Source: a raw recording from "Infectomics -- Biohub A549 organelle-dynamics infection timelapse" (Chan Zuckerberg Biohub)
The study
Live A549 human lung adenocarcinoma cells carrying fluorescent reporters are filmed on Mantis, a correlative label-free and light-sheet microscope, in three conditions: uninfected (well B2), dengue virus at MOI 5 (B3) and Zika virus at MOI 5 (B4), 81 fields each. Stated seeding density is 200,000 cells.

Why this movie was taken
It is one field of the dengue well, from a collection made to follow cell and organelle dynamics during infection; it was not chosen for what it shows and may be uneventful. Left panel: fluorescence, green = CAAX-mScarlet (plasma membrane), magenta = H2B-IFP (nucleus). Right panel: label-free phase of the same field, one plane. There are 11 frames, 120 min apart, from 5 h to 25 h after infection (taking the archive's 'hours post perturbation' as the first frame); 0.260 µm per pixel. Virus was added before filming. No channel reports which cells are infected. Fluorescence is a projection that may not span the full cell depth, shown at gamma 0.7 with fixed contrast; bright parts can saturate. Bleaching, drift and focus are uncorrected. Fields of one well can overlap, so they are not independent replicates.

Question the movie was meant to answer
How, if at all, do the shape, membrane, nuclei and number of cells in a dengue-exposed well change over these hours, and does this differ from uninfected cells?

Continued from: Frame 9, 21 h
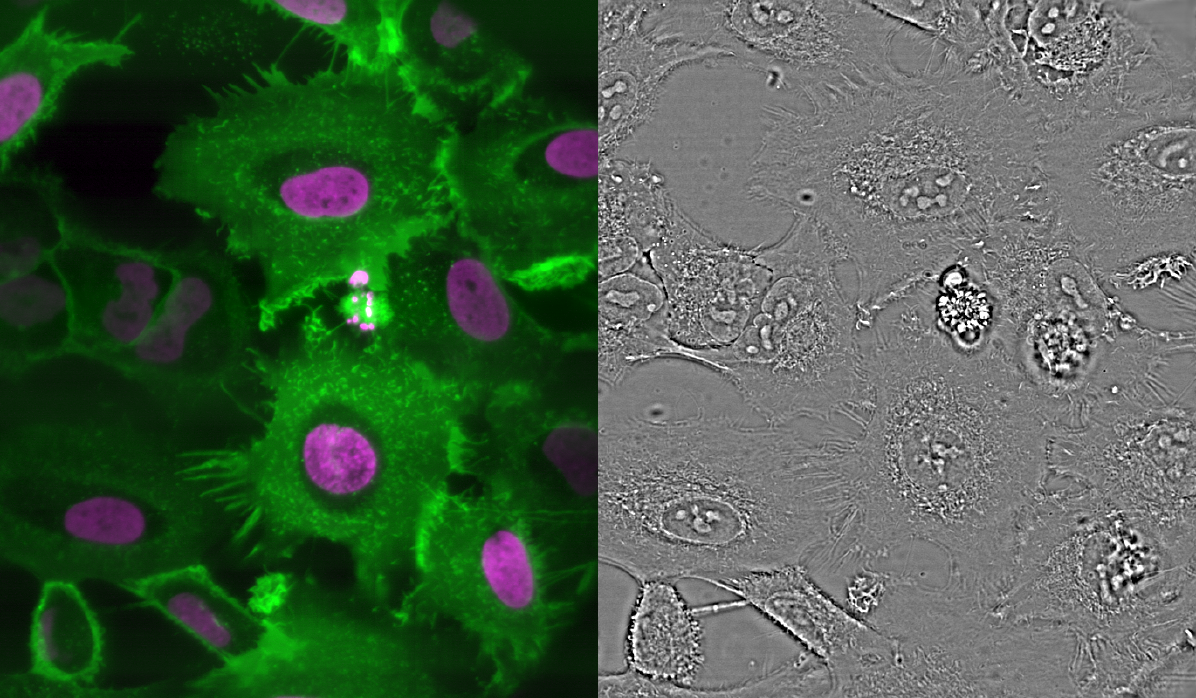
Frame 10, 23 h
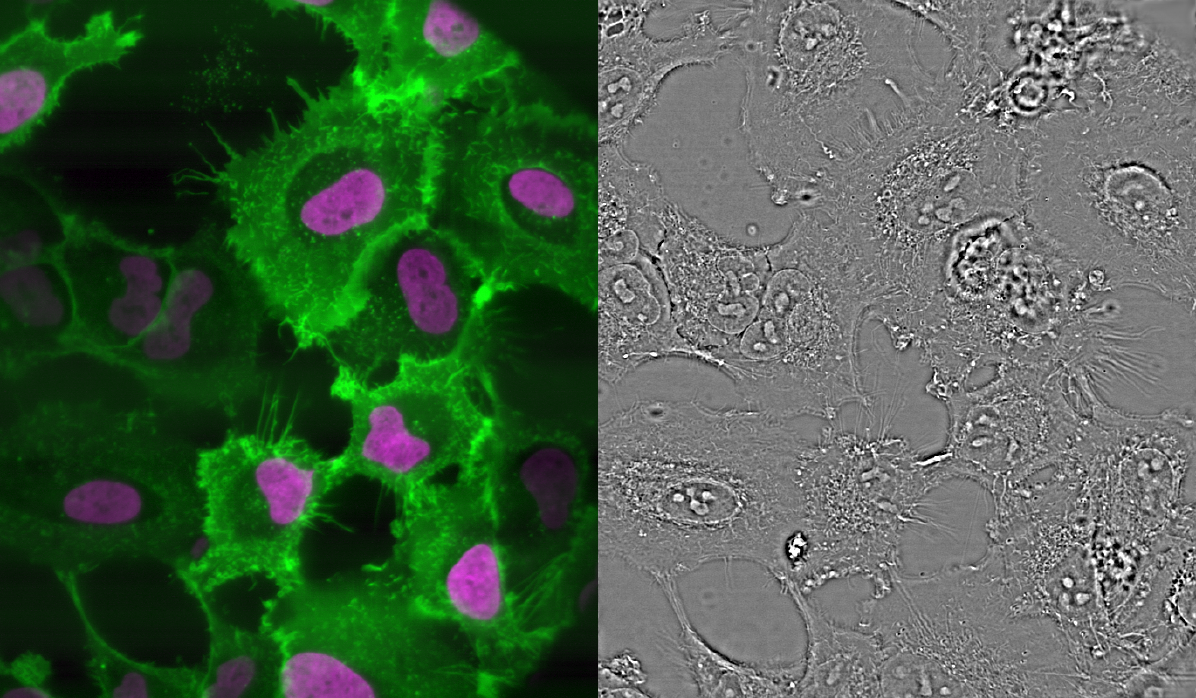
The flat cell below the central cell has most likely divided, but its daughters' chromatin has not fully separated. Two similarly bright H2B nuclei, each smaller than the original, now sit in compact cells on its former ground, joined by a narrow CAAX-rich bridge. A thin, beaded H2B thread runs through it from one nucleus to the other, a chromatin bridge that tugs the nearer nucleus into a point. In other cells, chromatin trapped here delays the final cut through Aurora B (PMC8699595). Rounding, chromosome separation and cleavage fell between frames. The lobed nuclei fit recent envelope reassembly, with the bridge adding strain. Infection status is unknown, and chromosomally unstable carcinoma cells could make such bridges without virus.

The apoptotic cell's H2B beads and dense CAAX signal have gone from their site. Two granular bodies now lie together over the dim-H2B neighbour in phase, so it has probably gathered both corpses, by engulfment or surface attachment; degradation or projection depth could explain the lost signal. Its nucleus is newly waisted, perhaps from this load. Another granular mass, including a round body with faint H2B speckles, now covers a cell near the upper edge, and a small H2B-positive fragment lies beside one daughter. These suggest further death, in or beyond the field.

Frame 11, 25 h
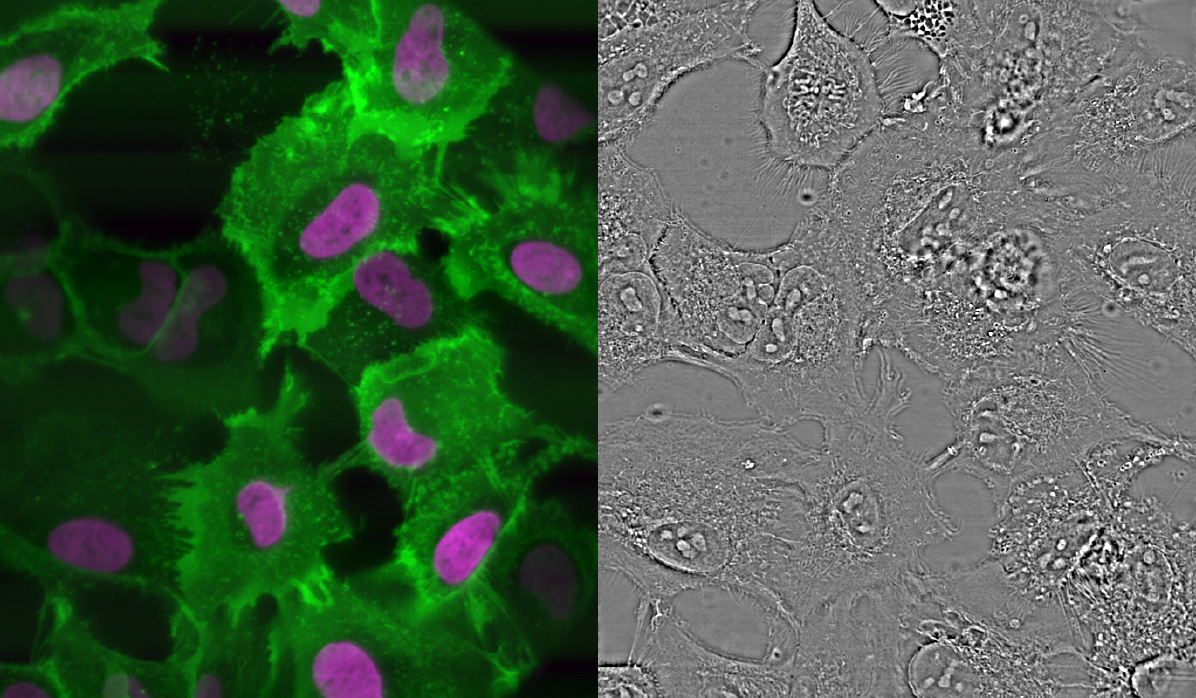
The probable daughters are respreading as early G1 cells while still tethered, which supports the division inferred at 23 h. The left one has spread into a broad sheet and the right one has built a wide lamella with a CAAX-rich ruffle, carrying their nuclei from about 31 to 40 µm apart. The H2B thread between them is now faint and discontinuous, and the left nucleus still tapers to a point toward it, so the chromatin bridge has probably been stretched thin or broken. CAAX-rich strands and a phase-bright bar with a bead remain between the cells, perhaps the intercellular bridge and midbody awaiting abscission. The right nucleus stays indented, its hollow facing the lamella, perhaps around the centrosome and Golgi.

A reporter-dim upper cell has contracted within a fringe of retraction fibres, and phase shows coarse bars in place of its nucleoli. It is probably entering mitosis, though H2B cannot confirm this.

The corpse material over the dim-H2B neighbour looks more dispersed, with CAAX puncta near its nucleus. This fits breakdown after engulfment, but surface fragmentation remains possible. Granular debris also remains over the cell near the upper edge.

By 25 h, the field shows ongoing motility, probable divisions and scattered deaths, without widespread cytopathic change. Whether dengue altered their rates requires infection labelling.

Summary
A549 cells move by pushing out actin-driven ruffles, gripping the substrate and contracting their rears. CAAX-mScarlet shows their membrane folds, and H2B-IFP shows how nuclei respond. From 5 to 11 h, compact cells spread and their indented nuclei smoothed, while one polarized cell drove its front into a neighbour. A rounded cell had probably divided by 7 h. The polarized cell probably collapsed into a granular sphere by 13 h and did not respread, suggesting death. From 15 to 19 h, cells repeatedly extended, retracted and changed polarity, and some nuclei indented and then recovered within hours. At 21 h the spread cell most likely died by apoptosis, with a blebbed body and beaded chromatin, while a lower cell had probably just divided. The flat cell divided by 23 h, leaving an H2B-positive chromatin bridge between its daughters that was faint and broken-looking at 25 h, when an upper cell looked mitotic. Motility, division and scattered death thus coexisted; infection itself was never visible.

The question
The movie answers the first part partly, and uninfected fields allow only a loose comparison. Cells covered about 64% of this field at 5 h, 83% at 11 h and 93% at 19 h, then stayed near 90%. Most nuclei stayed intact, with largely reversible shape changes; 21 h gives the clearest death, and 21–25 h support two divisions. Visible nuclei, including cut-off ones, rose roughly from 15 to 20, but migration across the borders and dim reporters prevent a reliable growth rate.

Three fields of the uninfected well also spread, ruffle, divide and carry some lobed nuclei, so these features are not specific to dengue. They reach 94–97% cover or more by 25 h, and their nuclei rise at least as much, but they began at different densities. Large granular bodies are present at 25 h in all three dengue-well fields examined; none is obvious in the control fields then, although one control field has a granular pair at 17 h that is gone by 19 h. This hints at more late death or slower clearance in the dengue well. With one well each, possible overlap and no infection marker, a dengue effect is neither shown nor excluded.

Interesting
1. In the reporter-dim group one nucleus folds at 11 h and stays C-shaped beside a waisted neighbour to 25 h, whereas the central cell's nucleus recovers. Crowding or organelle pressure could explain this; viral ER remodelling is a guess, weakened by lobed nuclei in uninfected fields. Confidence is high for the shapes, low for the cause. Stain dengue NS3 or dsRNA, ER, Golgi and lamin in infected and control cells.

2. Epithelial neighbours may clear corpses: granular bodies collect over the dim-H2B cell at 21–23 h and disperse by 25 h, and another body loosens beside a lower-right nucleus from 15 h. Engulfment is moderately likely, and its effect on virus is unknown. Test with z-stacks, LAMP1, a pH-sensitive corpse dye and viral RNA.

3. The 23 h daughters share a beaded chromatin thread. In other cells such bridges hold back abscission through Aurora B and can break under traction (PMC8699595), which fits the fading thread as these daughters crawl apart. Confidence is high for the bridge at 23 h, low for its breakage and for any link to dengue. Film at minutes per frame with midbody, Aurora B and DNA-damage markers, and count bridges in infected and control cells.

